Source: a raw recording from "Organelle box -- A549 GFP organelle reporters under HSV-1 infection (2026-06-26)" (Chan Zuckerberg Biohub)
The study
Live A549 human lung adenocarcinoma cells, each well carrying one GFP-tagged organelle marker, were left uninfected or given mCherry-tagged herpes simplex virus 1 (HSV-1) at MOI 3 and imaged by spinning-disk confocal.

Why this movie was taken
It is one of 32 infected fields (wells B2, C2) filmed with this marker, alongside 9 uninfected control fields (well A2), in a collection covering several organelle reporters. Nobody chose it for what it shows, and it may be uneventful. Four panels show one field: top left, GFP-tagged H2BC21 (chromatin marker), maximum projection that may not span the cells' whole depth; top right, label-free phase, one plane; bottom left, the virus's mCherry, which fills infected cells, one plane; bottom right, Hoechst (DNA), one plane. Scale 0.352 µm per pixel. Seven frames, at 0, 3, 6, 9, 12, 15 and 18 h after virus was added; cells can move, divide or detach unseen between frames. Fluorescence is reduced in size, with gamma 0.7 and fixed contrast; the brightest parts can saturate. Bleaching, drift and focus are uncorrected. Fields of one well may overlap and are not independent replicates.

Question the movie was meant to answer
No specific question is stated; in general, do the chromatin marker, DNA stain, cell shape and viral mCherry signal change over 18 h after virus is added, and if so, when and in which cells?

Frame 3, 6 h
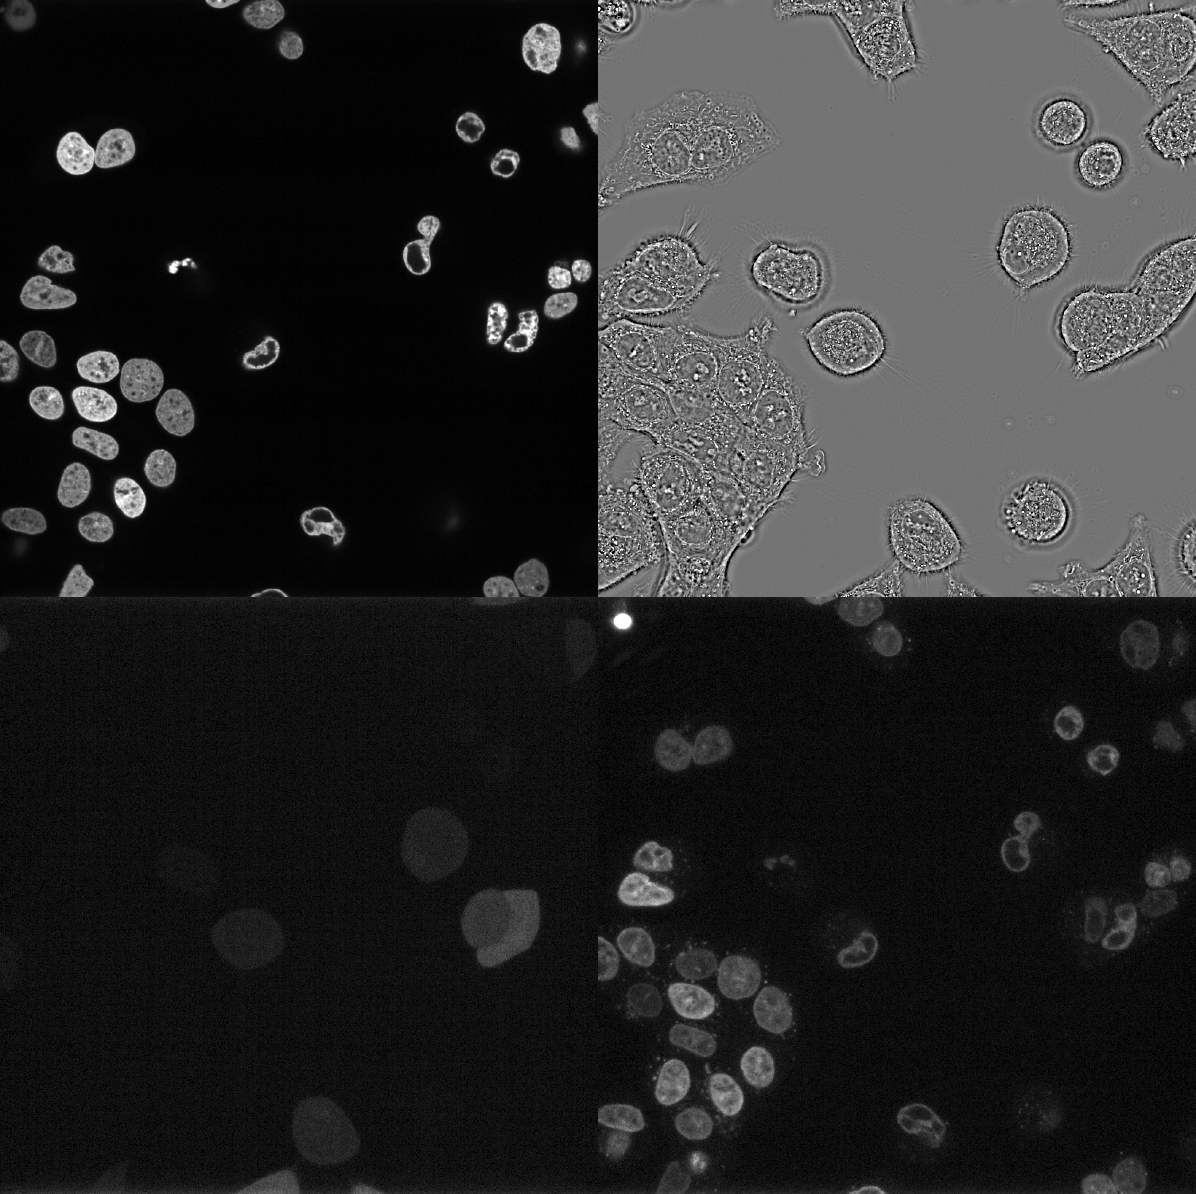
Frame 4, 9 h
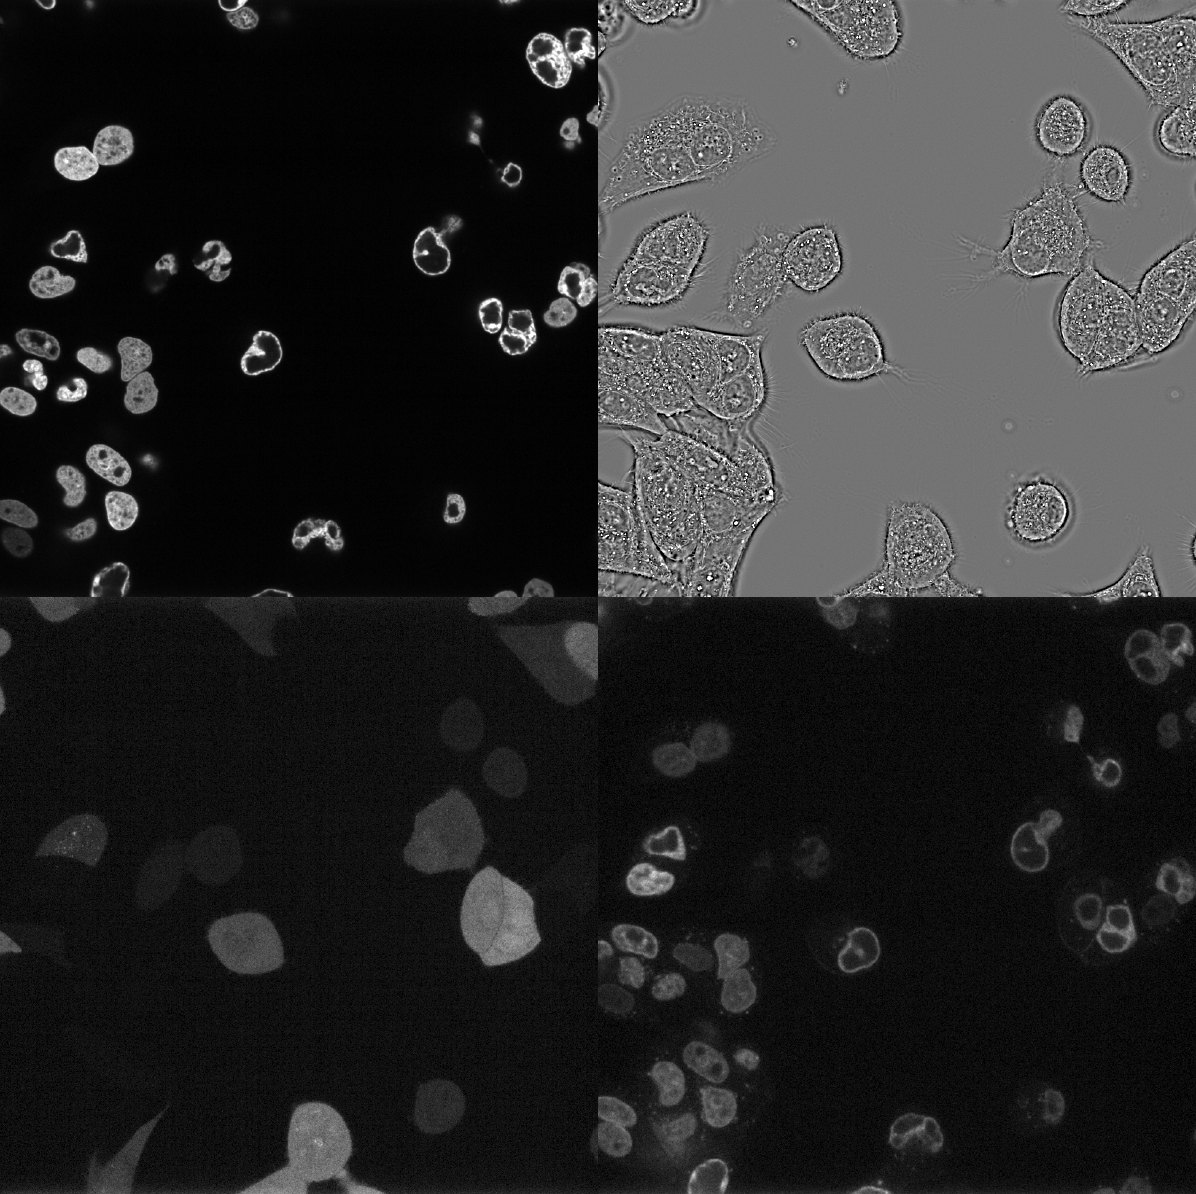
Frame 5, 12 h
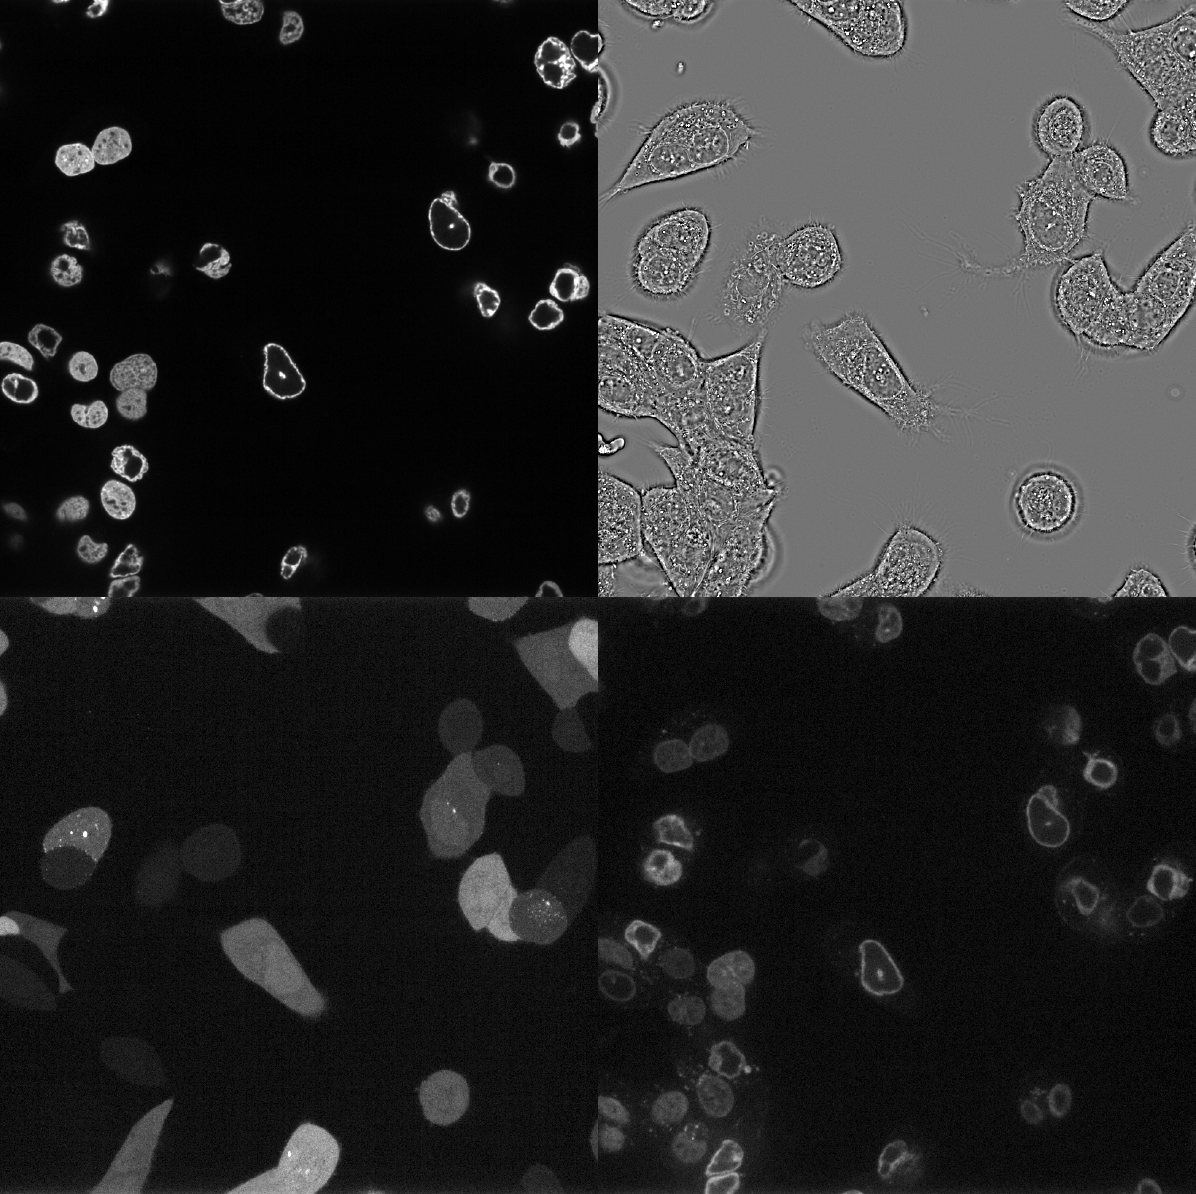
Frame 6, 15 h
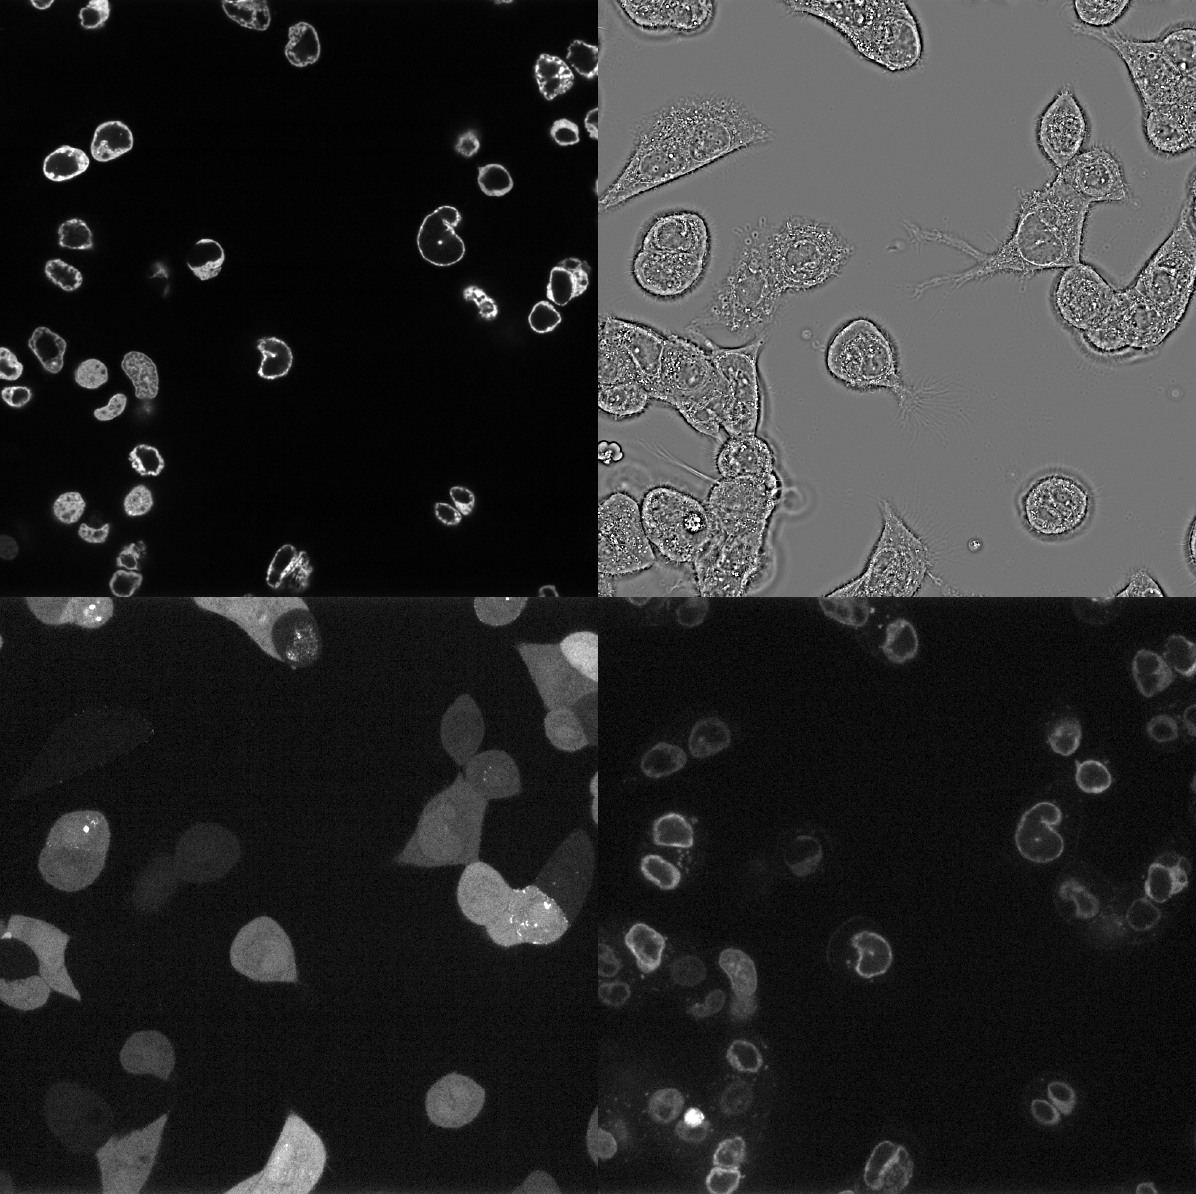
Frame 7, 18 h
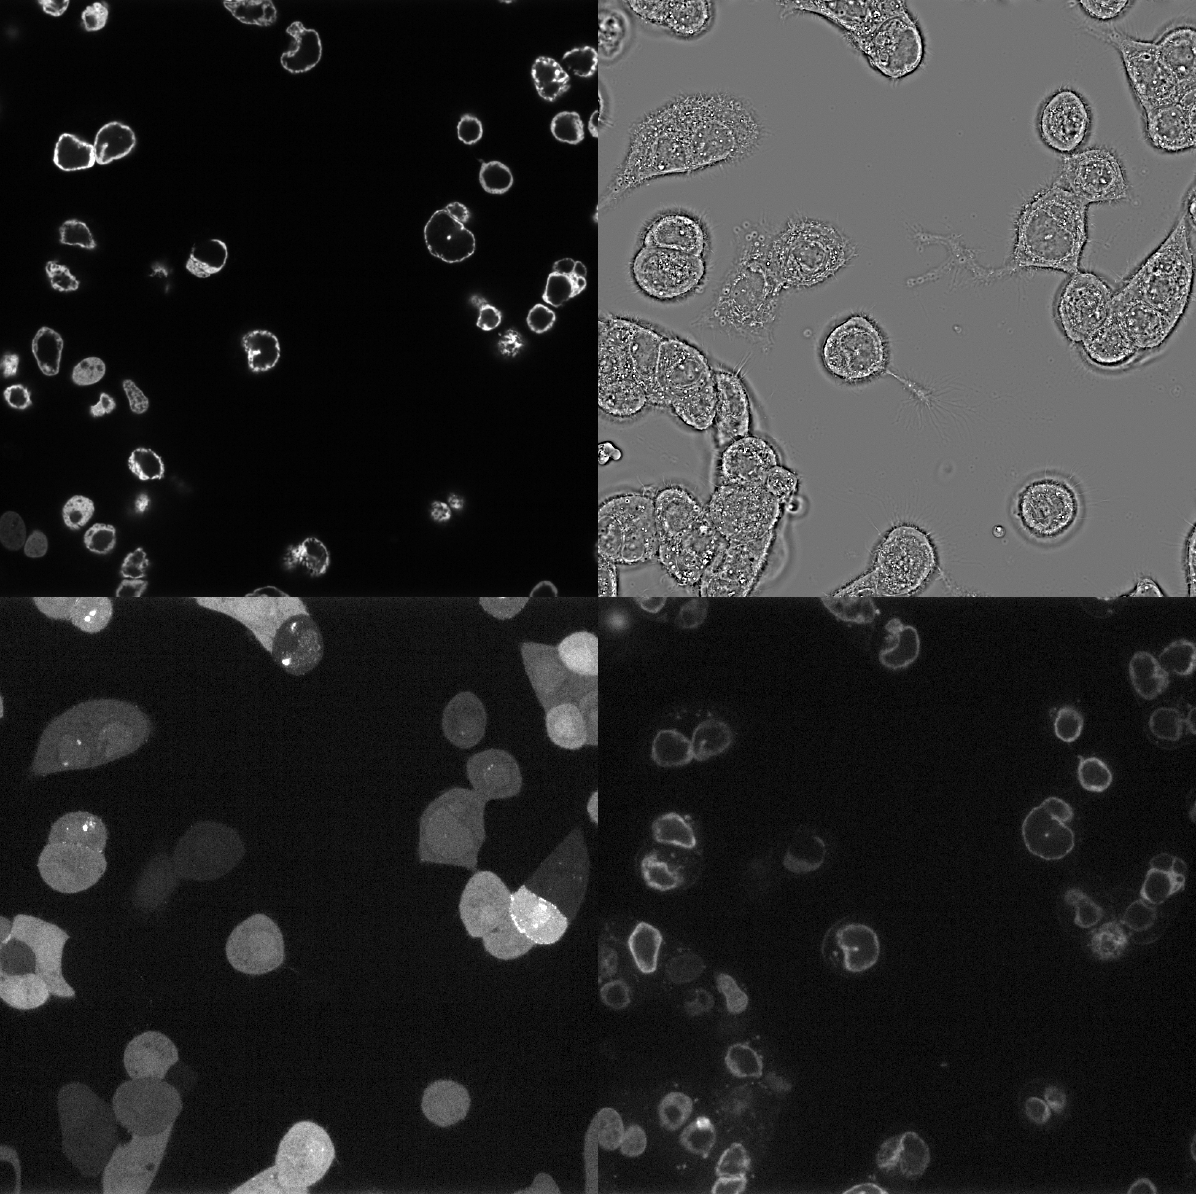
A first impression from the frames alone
Chromatin displacement and viral reporter build up in opposite orders in two cells of one field. Frames: the upper-left nuclei are mottled at 12 h and extensively hollow in H2BC21 and Hoechst at 15 h, when mCherry is only just detectable; most reporter arrives by 18 h. A lower-island cell is plainly mCherry-positive at 15 h with nuclei still mottled, and central holes appear only at 18 h. Knowledge: host chromatin is pushed aside as viral replication compartments grow, whereas the reporter depends on its own promoter and on protein synthesis. Inference: genome replication and reporter output may be limited by different things in different cells, such as incoming dose, arrest before DNA replication, or weak translation. mCherry alone would then misstage infection. The contrast is clear; the cause is not.

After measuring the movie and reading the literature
Virus reporter and nuclear hollowing are loosely matched
In herpes-infected lung cells, one cell's nuclei were already hollow when the virus's red reporter was barely visible, while a nearby cell was redder with its nuclei still unhollowed; hollow nuclei with a faint reporter were seen in 13 of 14 hand-checked cases, red nuclei not yet hollow in only 2 of 10, and no cell shows a proven reversed order.

First, what failed. No cell is shown to hollow before its reporter, and the population excess of 'reporter first' cells mostly did not survive inspection. Cause and mechanism are untested: that needs denser sampling, z-stacks, a replication marker and an inhibitor.

When HSV-1 replicates, its compartments push host chromatin to the rim; PMC6832731 shows this with tagged H2B. Does viral mCherry follow in a fixed way?

The two named cells look much as described. The upper-left binucleate cell is mottled without mCherry at 12 h; at 15 h holes fill 36-38% of each nucleus with mCherry about 3; at 18 h it is about 37. The lower-island binucleate cell is faintly positive at 12 h, clearly so at 15 h (7-8) with mottled nuclei, and holed at 18 h. Uninfected nuclei never exceed 1.79 in mCherry.

Order: in the first cell both events share one 3 h gap; in the second mCherry leads. Among 69 tracked nuclei with both onsets, 40 tie, 26 show mCherry first and 3 hollowing first, none of them secure. The set omits nuclei that never became positive.

Spread: automatic scoring suggested that no single reporter level marks hollowing (38 of 58 fit). Hand-checking weakened this. Hollow nuclei with faint or no mCherry are real in 13 of 14 cases, over all four infected fields and both wells. Nuclei with plain mCherry but no hole are real in only 2 of 10; the rest were already patchy or holed, which the score missed. Faint reporter at first hollowing is therefore common, as expected if both rise quickly together; the lower-island cell is the less usual one.

Could imaging have produced it? H2BC21 is a maximum projection, which can hide holes; Hoechst and mCherry are single planes. A Hoechst-dark spot at 15 h sits where the lower-island hole later forms, within control depth. The in-plane total differs only 1.4-fold. These could explain part of the contrast. Yet at 18 h its holes are still smaller than the upper-left cell's at 15 h, with far more mCherry.

The nearest paper opened, PMC10901367, found weak correlation between early and late reporter onsets in single cells; PMC5161387 partly disagrees. Left as new is only the pairing of reporter with host chromatin. That mCherry brightness alone can misstage single cells is modestly supported. One B2_9 cell, hollow for 9 h with near-background mCherry, is the better lead, but its signal cannot be separated from scatter until perhaps 18 h, and a reporter-defective virus could explain it.

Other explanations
1. Truly opposite order in the upper-left cell: about 10%. For: large holes with mCherry only about 3. Against: reporter is detectable in the same frame, and mCherry maturation delays visibility.

2. Geometry (flat wide cell against small thick cell, single mCherry plane): about 50% as part of the cause, 15% as all. For: 1.4-fold difference in in-plane total. Against: a mottled cell still has more than a strongly hollow one.

3. Lower-island nuclei already hollow at 15 h but hidden by the H2BC21 maximum projection or outside the Hoechst plane: about 30%, raised after a check showed that the hole score misses early holes. For: Hoechst-dark spot at the later hole site. Against: depth within control range. At 18 h its holes (0.10 / 0.30) remain smaller than the upper-left holes at 15 h (0.38 / 0.36), with about five times the mean mCherry.

4. Arrest before DNA replication, or weak translation: untested. Holes by 18 h speak against permanent arrest; the upper-left rise from 3 to 37 speaks against lasting weak translation.

5. Focus, bleaching, saturation: under 5%. Saturated nuclear pixels 0-8% at 15-18 h; background stable.

6. Tracking error: does not affect the two named cells, followed by eye, but does affect population counts; at least one of the ten looks like a shrunken or wrongly linked nucleus.

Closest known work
Nearest: PMC10901367 (passages opened): dual-reporter HSV-1 in single neurons and Vero cells; early and later reporter onset only weakly correlated (R² 0.23 and 0.22). Same: variable lag between infection markers in one cell. Differs: two reporters, no host chromatin. Left as new: only the pairing of diffuse reporter with host-chromatin hollowing in tracked A549 cells, at 3 h steps.

PMC6832731 (passages opened): H2B-ECFP moves to the periphery concurrently with enlarging ICP4 compartments. Same: hollow H2B nuclei. Differs: no diffuse reporter comparison in the passages read.

PMC5161387 (passages opened): CMV-driven mCherry correlates with a late viral protein and relative brightness persists. Partly contrary: reporter was a good surrogate for viral gene expression.

PMC5676043 (passages opened): CFP lag, slope and total vary greatly between HSV-1-infected cells. No chromatin in the passages read.

PMC7948757 (passages opened): two-reporter timestamping into four stages, mixed at each time.

PMC6570482 (passages opened): variable viral expression; some ICP4-positive cells abort before replication compartments.

PMC10374626 (passages opened): fixed cells classified by ICP4/ICP27 and presence of compartments.

PMC12153267 (abstract opening only): late protein level and progeny yield.

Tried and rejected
Rim-to-centre ratio missed the lower-island upper nucleus's 18 h hole (0.62). Largest-dark-area fraction separates clear positives from controls but also leaves this nucleus at 0.10, and misses divided or patchy holes.

The claim in my first draft that 10 nuclei with mCherry over 6 before hollowing rule out sampling alone was rejected: only 2 of 10 pass the eye check. With a lower hole threshold (0.10) the 10 fall to 4, although they stay at 6-10 for other thresholds and Hoechst.

The percentile ranks of the two cells (13th; 52nd-59th) use mCherry at the first hollow frame, after up to 3 h of rise, so they do not show that either cell is typical; with only 2 of 10 accepted, the lower-island state looks uncommon.

'Full nucleus, high mCherry' at 18 h was rejected: many had been hollow earlier or were small. C2_6 (43,67) is a slow riser with several small holes by 18 h. One C2_12 low-mCherry hit (76,257) is not hollow by eye. The lower-island 18 h total was discarded because the mask merged with a neighbour.

